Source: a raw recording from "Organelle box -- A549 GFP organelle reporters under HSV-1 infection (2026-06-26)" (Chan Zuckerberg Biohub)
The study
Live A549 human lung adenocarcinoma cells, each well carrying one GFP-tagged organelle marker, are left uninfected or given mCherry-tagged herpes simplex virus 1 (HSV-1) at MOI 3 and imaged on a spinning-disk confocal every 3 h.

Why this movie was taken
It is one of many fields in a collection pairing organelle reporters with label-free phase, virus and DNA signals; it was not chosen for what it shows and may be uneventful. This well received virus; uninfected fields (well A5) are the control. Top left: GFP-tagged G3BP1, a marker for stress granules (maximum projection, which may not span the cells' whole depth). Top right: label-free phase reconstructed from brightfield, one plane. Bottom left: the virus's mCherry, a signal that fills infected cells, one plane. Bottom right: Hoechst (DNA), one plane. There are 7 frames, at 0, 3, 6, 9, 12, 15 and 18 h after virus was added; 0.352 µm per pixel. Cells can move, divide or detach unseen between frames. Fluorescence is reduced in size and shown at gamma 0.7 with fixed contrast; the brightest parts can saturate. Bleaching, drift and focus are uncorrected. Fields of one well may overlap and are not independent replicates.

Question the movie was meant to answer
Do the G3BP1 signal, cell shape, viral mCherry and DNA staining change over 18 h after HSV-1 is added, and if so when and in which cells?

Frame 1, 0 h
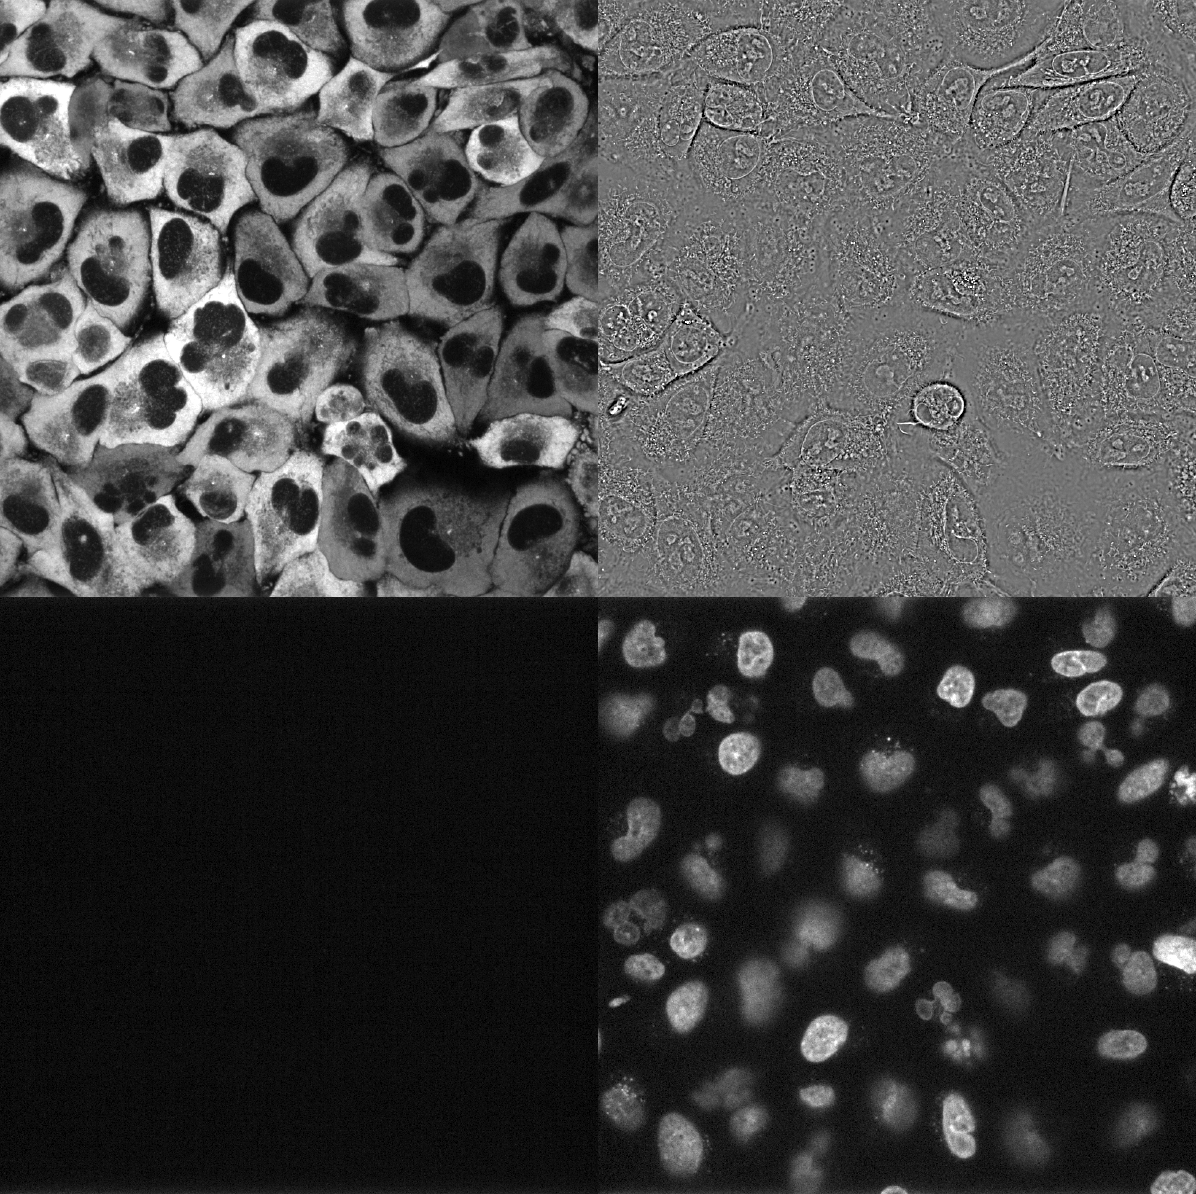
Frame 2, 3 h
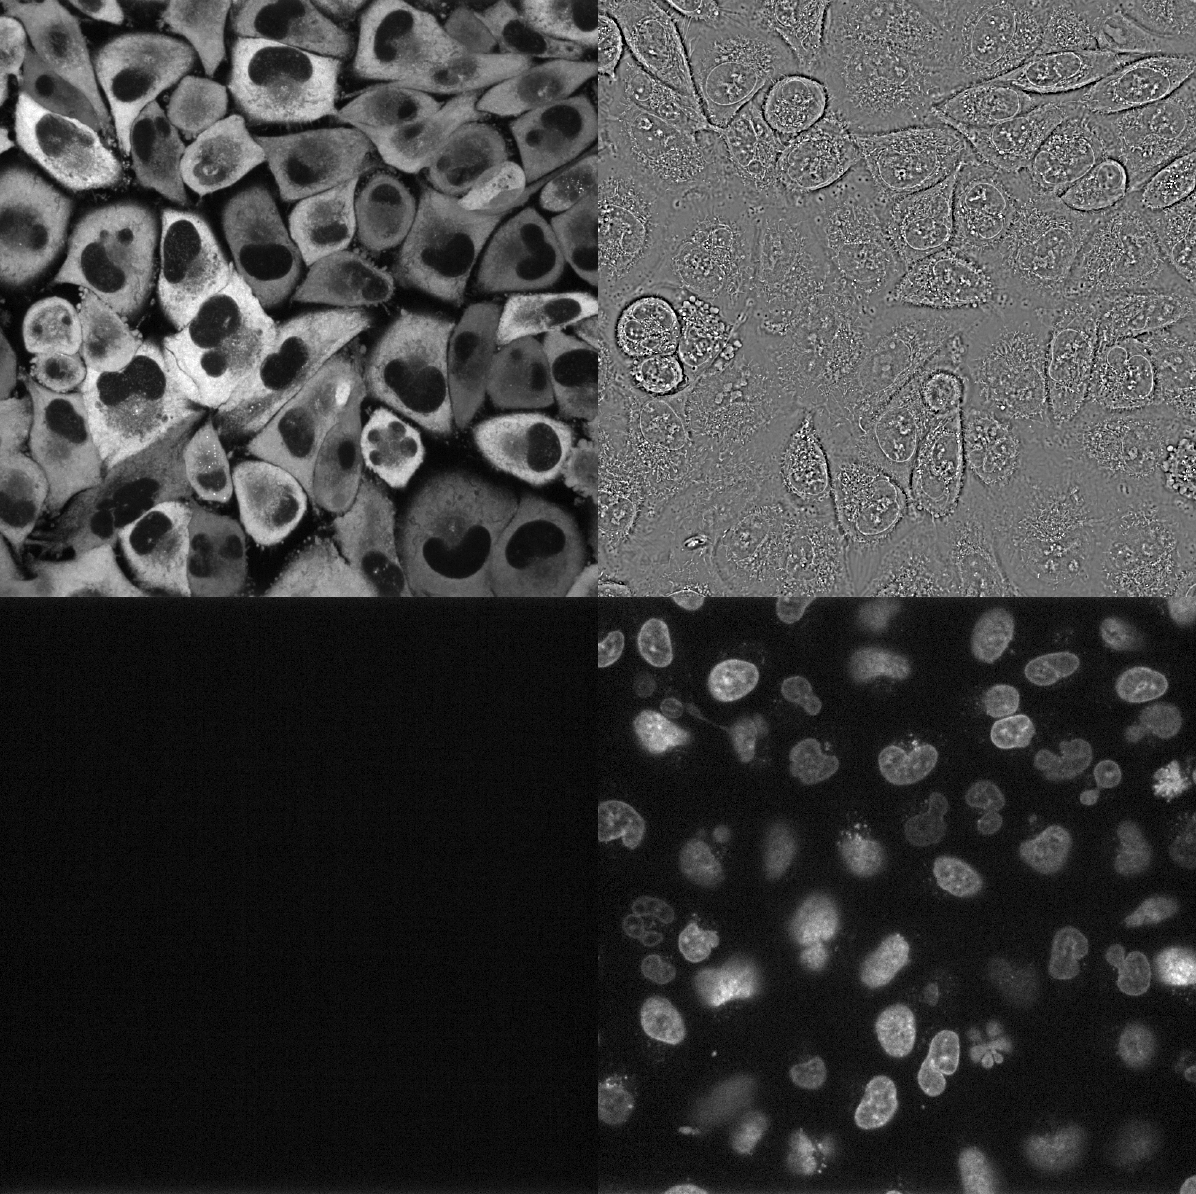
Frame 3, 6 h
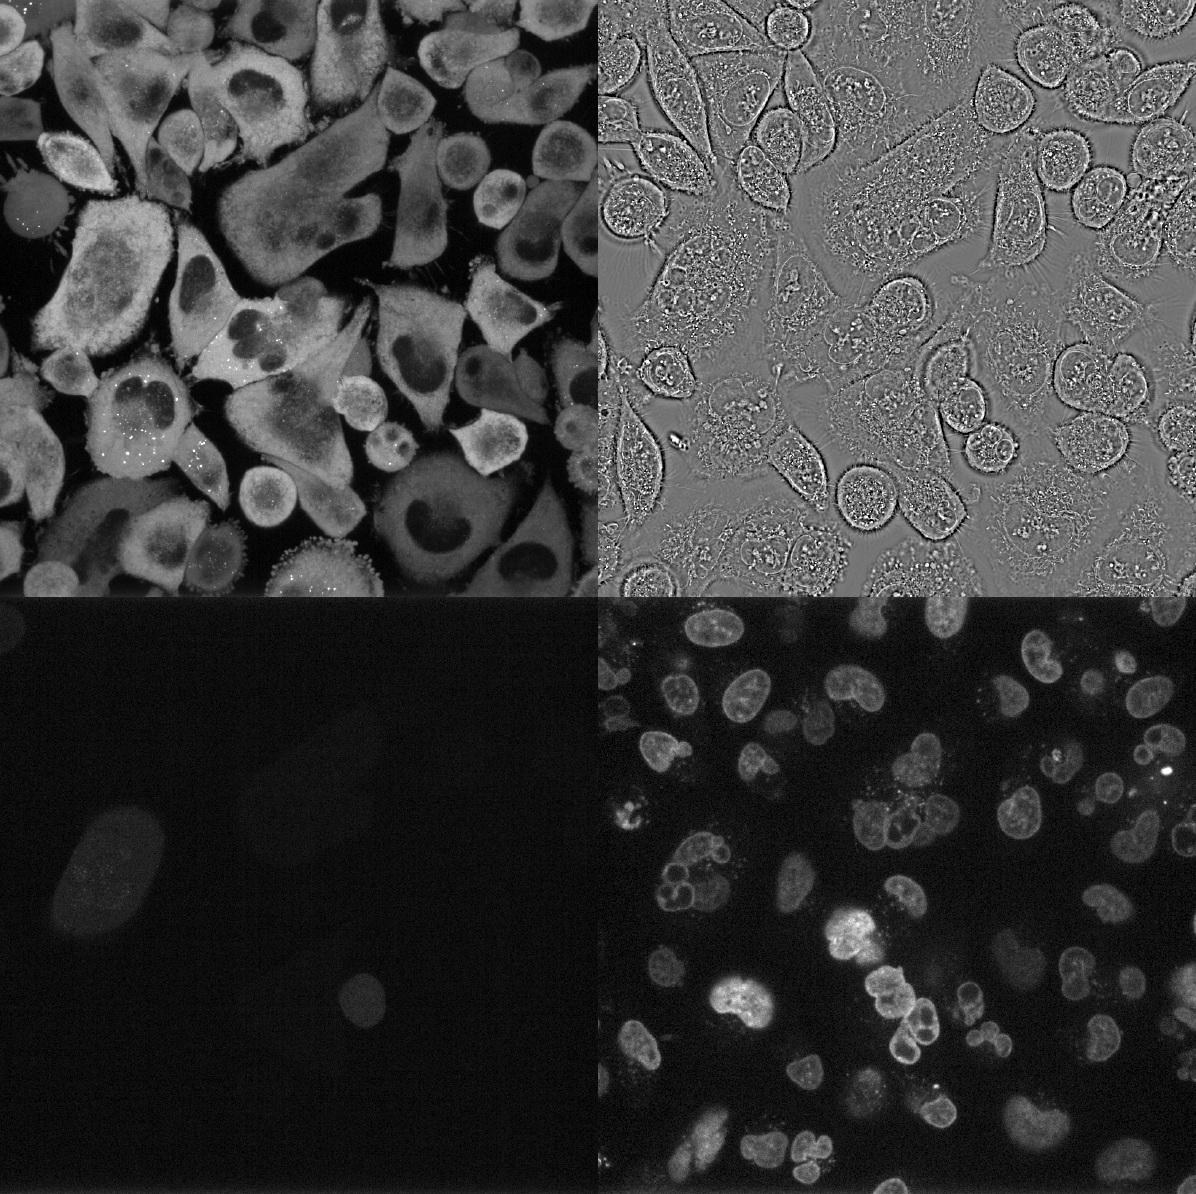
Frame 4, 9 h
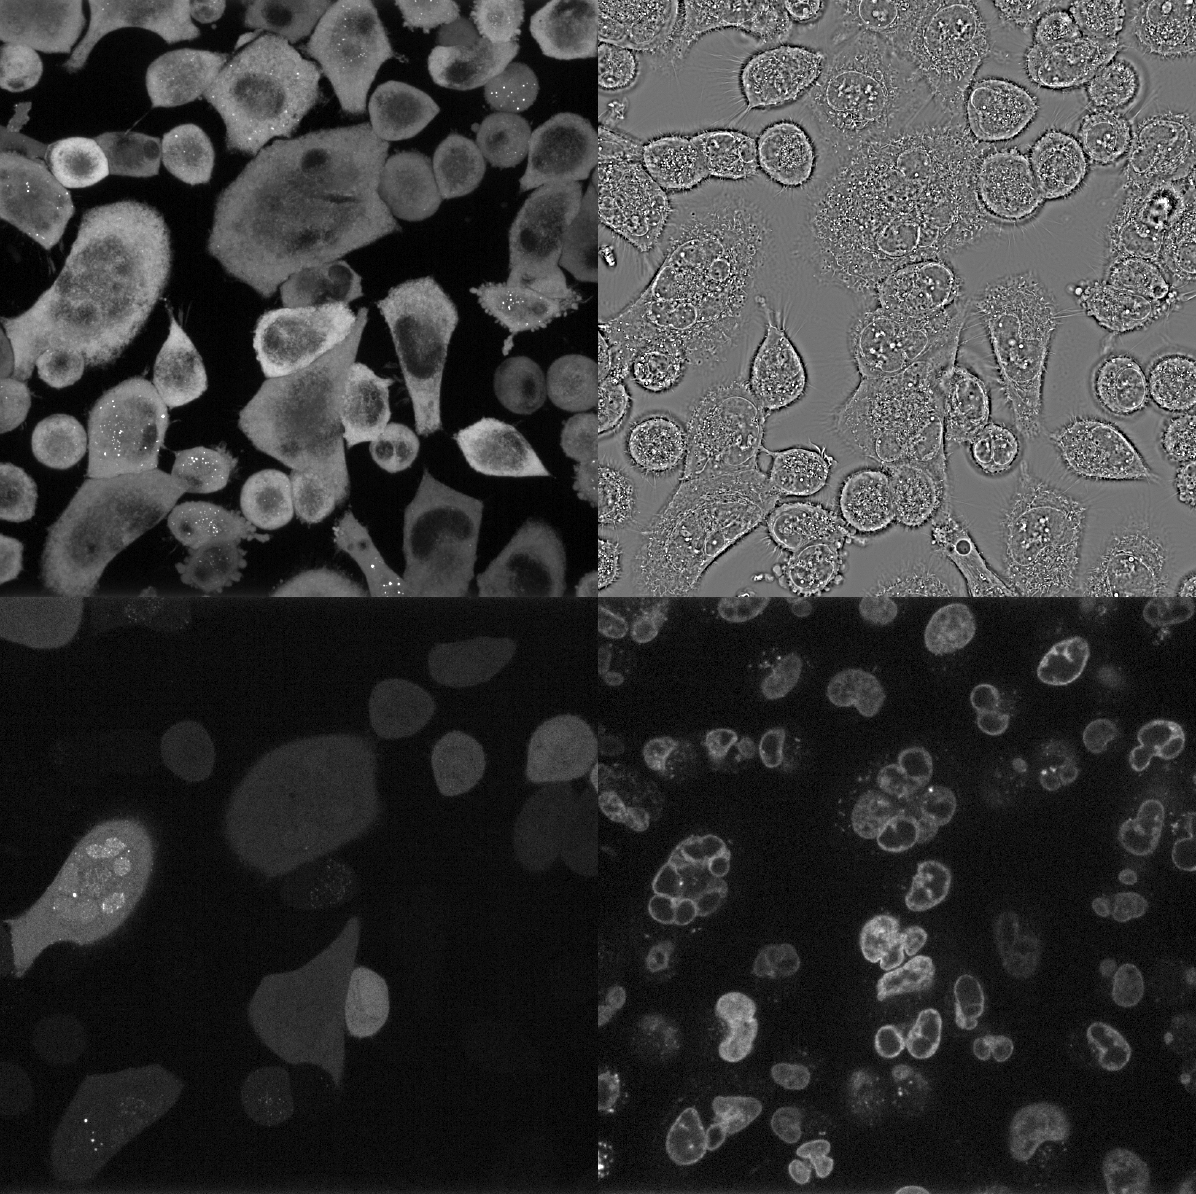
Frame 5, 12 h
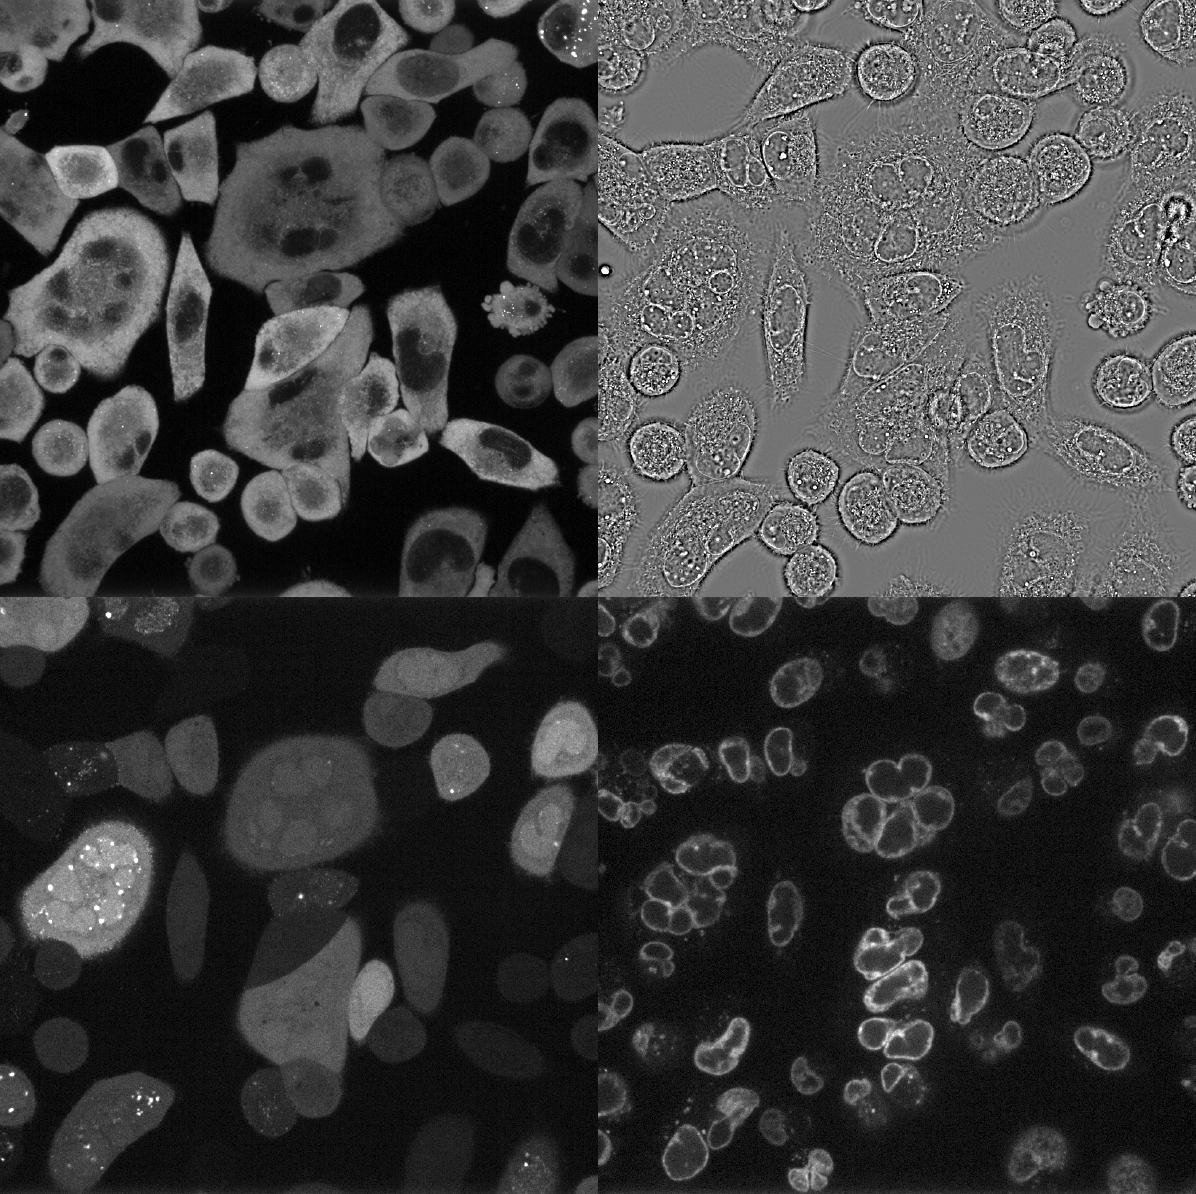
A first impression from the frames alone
Cells apparently fuse between 3 and 6 h, before the viral reporter is more than barely detectable. At 3 h separately bounded cells with different G3BP1 levels occupy this place. At 6 h one large two-armed cell with several nuclear bodies and nearly even G3BP1 lies there, a cleft narrows to a slit at 9 h, and the slit is gone by 12 h. mCherry in the central cell is only just visible at 6 h. HSV-1 fusion from newly made glycoproteins is usually a later event, so the timing allows three readings: fusion from without by incoming virions, early glycoprotein expression below reporter detection, or fusion of cells already primed to merge. Fusion is inferred from lost boundaries and mixed G3BP1; the viral cause is not shown.

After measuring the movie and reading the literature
Herpes-infected lung cells fuse by six hours
In one closely followed case, about four separate lung cells seen 3 hours after herpes simplex virus was added had become one many-nucleus cell by 6 hours, the same frame in which the virus's red reporter was first detected in it.

What cannot be tested here comes first: why the cells fused. There is no membrane dye, glycoprotein stain, protein-synthesis block, named virus strain or imaging between 3 and 6 h.

The merger itself is well supported in 1 of 1 event measured. In the middle of C5_8, four bounded A549 cells with different G3BP1 levels are present at 3 h; at 6 h one two-armed cell lies there with about four nuclei, one recognisable by its bilobed shape since 0 h. Donor areas sum to 15,666 pixels and the product covers 16,799; donor G3BP1 sums to 882 thousand units and the product to 905 thousand. Allowing for the frame-wide decline, the product is about 12% higher than four donors predict, and five donors would fit the GFP better, although the fifth appears still separate. The brightest donor's level (100) is gone and the dim left donor's side has risen from 50 to 71, as mixing predicts; but the upper and right arms stay near their own donors' levels, so mixing may be incomplete. I drew the outlines unblinded.

The signal is a maximum projection, so neither area nor summed brightness is strictly conserved. Projection alone is unlikely to have made the event, because single-plane phase and mCherry also show one cell. The left cell is a probable second case; one likely donor was already multilobed or multinucleate.

The reporter does not lag visibly. Central mCherry goes from 12.3 to 17.5 grey levels, and the left cell reaches 34. Fusion and reporter appear in the same frame, so their order is unknown. Two compact cells are equally or more positive than the central cell.

At 6 h one of about four central nuclei is visibly hollow (0.59; others 0.69-0.88), and the left cell holds a hollow nucleus (0.39) beside a solid one (0.97). I infer that an advanced infected cell joined lagging neighbours; focus varies, so this is suggestive.

Large multinucleate cells arise in 4 of 4 infected fields opened, by 6 h in two clearly, one probably, and by 9 h in the fourth. None was noticed in 2 of 2 uninfected fields. Cluster counts agree at 9 h (2-4 against 0) but not in every field at 6 h (3, 0, 3, 0), and they give occasional false hits. Two infected wells and one sparser control well mean association only.

Fusion from newly made glycoproteins is my best explanation (65%). Fusion from without in print was dramatic by 3 h at MOI 50, but different cells and dose leave it open. PMC5962101 is the nearest opened paper, with a fusion-sensitive period around 4-6 h under drug. HSV-1 syncytia are long known; only the live A549 timing is left, a small detail.

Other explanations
1. Fusion from without by input virions: about 15%. For: early; strain unknown, so a fusogenic one is possible. Against: in PMC1779275 it was evident by 30-45 min and dramatic by 3 h at MOI 50, whereas cells here are still bounded at 3 h at MOI 3 and fused cells keep appearing to 9 h or later. MOI and cell type differ, so this is indirect; not excluded.

2. Cells primed to merge, or existing multinucleate cells spreading or moving in: about 12% overall, lower for the central cell. For: multilobed and multinucleate cells exist at 0 h and in controls, one apparent donor of the left cell is one, and controls are sparser. Against: area, nuclei and GFP of the central cell.

3. Crowding or overlap in projection: about 8%. Against: single-plane phase and mCherry also show one continuous cell. For: GFP regions partly resemble their nearest donors.

The first reader's 'before the reporter is more than barely detectable' is true only as a description of the central and lower cells; an order of fusion before expression is not shown.

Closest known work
Nearest opened: PMC5962101 (passages). HSV-1 fusion depends on host PTP1B. Vero cells, wild-type strains at MOI 0.5-3, salubrinal-induced syncytia scored mostly at 12-18 h; drug could be added as late as 4 h without loss, half the fusion if added at 6 h, none at 8-10 h. Same: HSV-1 syncytia, similar MOI. Differs: drug-induced, fixed end points, not A549, no live reporter. Left as new: only a live view in A549 of one merger dated to 3-6 h, in the frame of first reporter signal.

PMC1779275 (opened by passages): fusion from without by ANG path in CHO-nectin-2, 30-45 min to 3 h with cycloheximide. Same: early HSV-1 fusion. Differs: faster, MOI 50, no viral protein synthesis.

PMC10675736 (opened by passages): strain-dependent syncytia in Vero cells, MOI 0.01, 24 h. Same: gathered nuclei in fused cells. Differs: late end point.

Not opened, abstract or its opening only: PMC10892784 (hyperfusogenic gB), PMC12499918 (rapid evolution to syncytial plaques), PMC5676043 (single-cell HSV-1 time-lapse; fusion not checked).

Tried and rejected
GFP sampling in small discs was unreliable, since some points fell on nuclei or gaps; replaced by outlines. Phase-correlation shift was up to about 16 px between 3 and 6 h and mixes with cell movement; no correction applied. Nuclear-cluster counts found known fused cells at 6 h but also flagged bright touching nuclei at 0-3 h and once in each control, so they are support only. The centre/rim score gave 0.73 for a nucleus that looks ring-like, so it misses some hollow nuclei and depends on where the centre is placed. 

Projection: GFP is a maximum projection, which does not conserve total protein, and cell area changes with rounding or spreading; agreement of the sums could be partly chance. Gamma was undone for GFP but not mCherry or Hoechst, so those numbers are display grey. Saturation is minor in GFP after 0 h. Bleaching was not separated from biology.

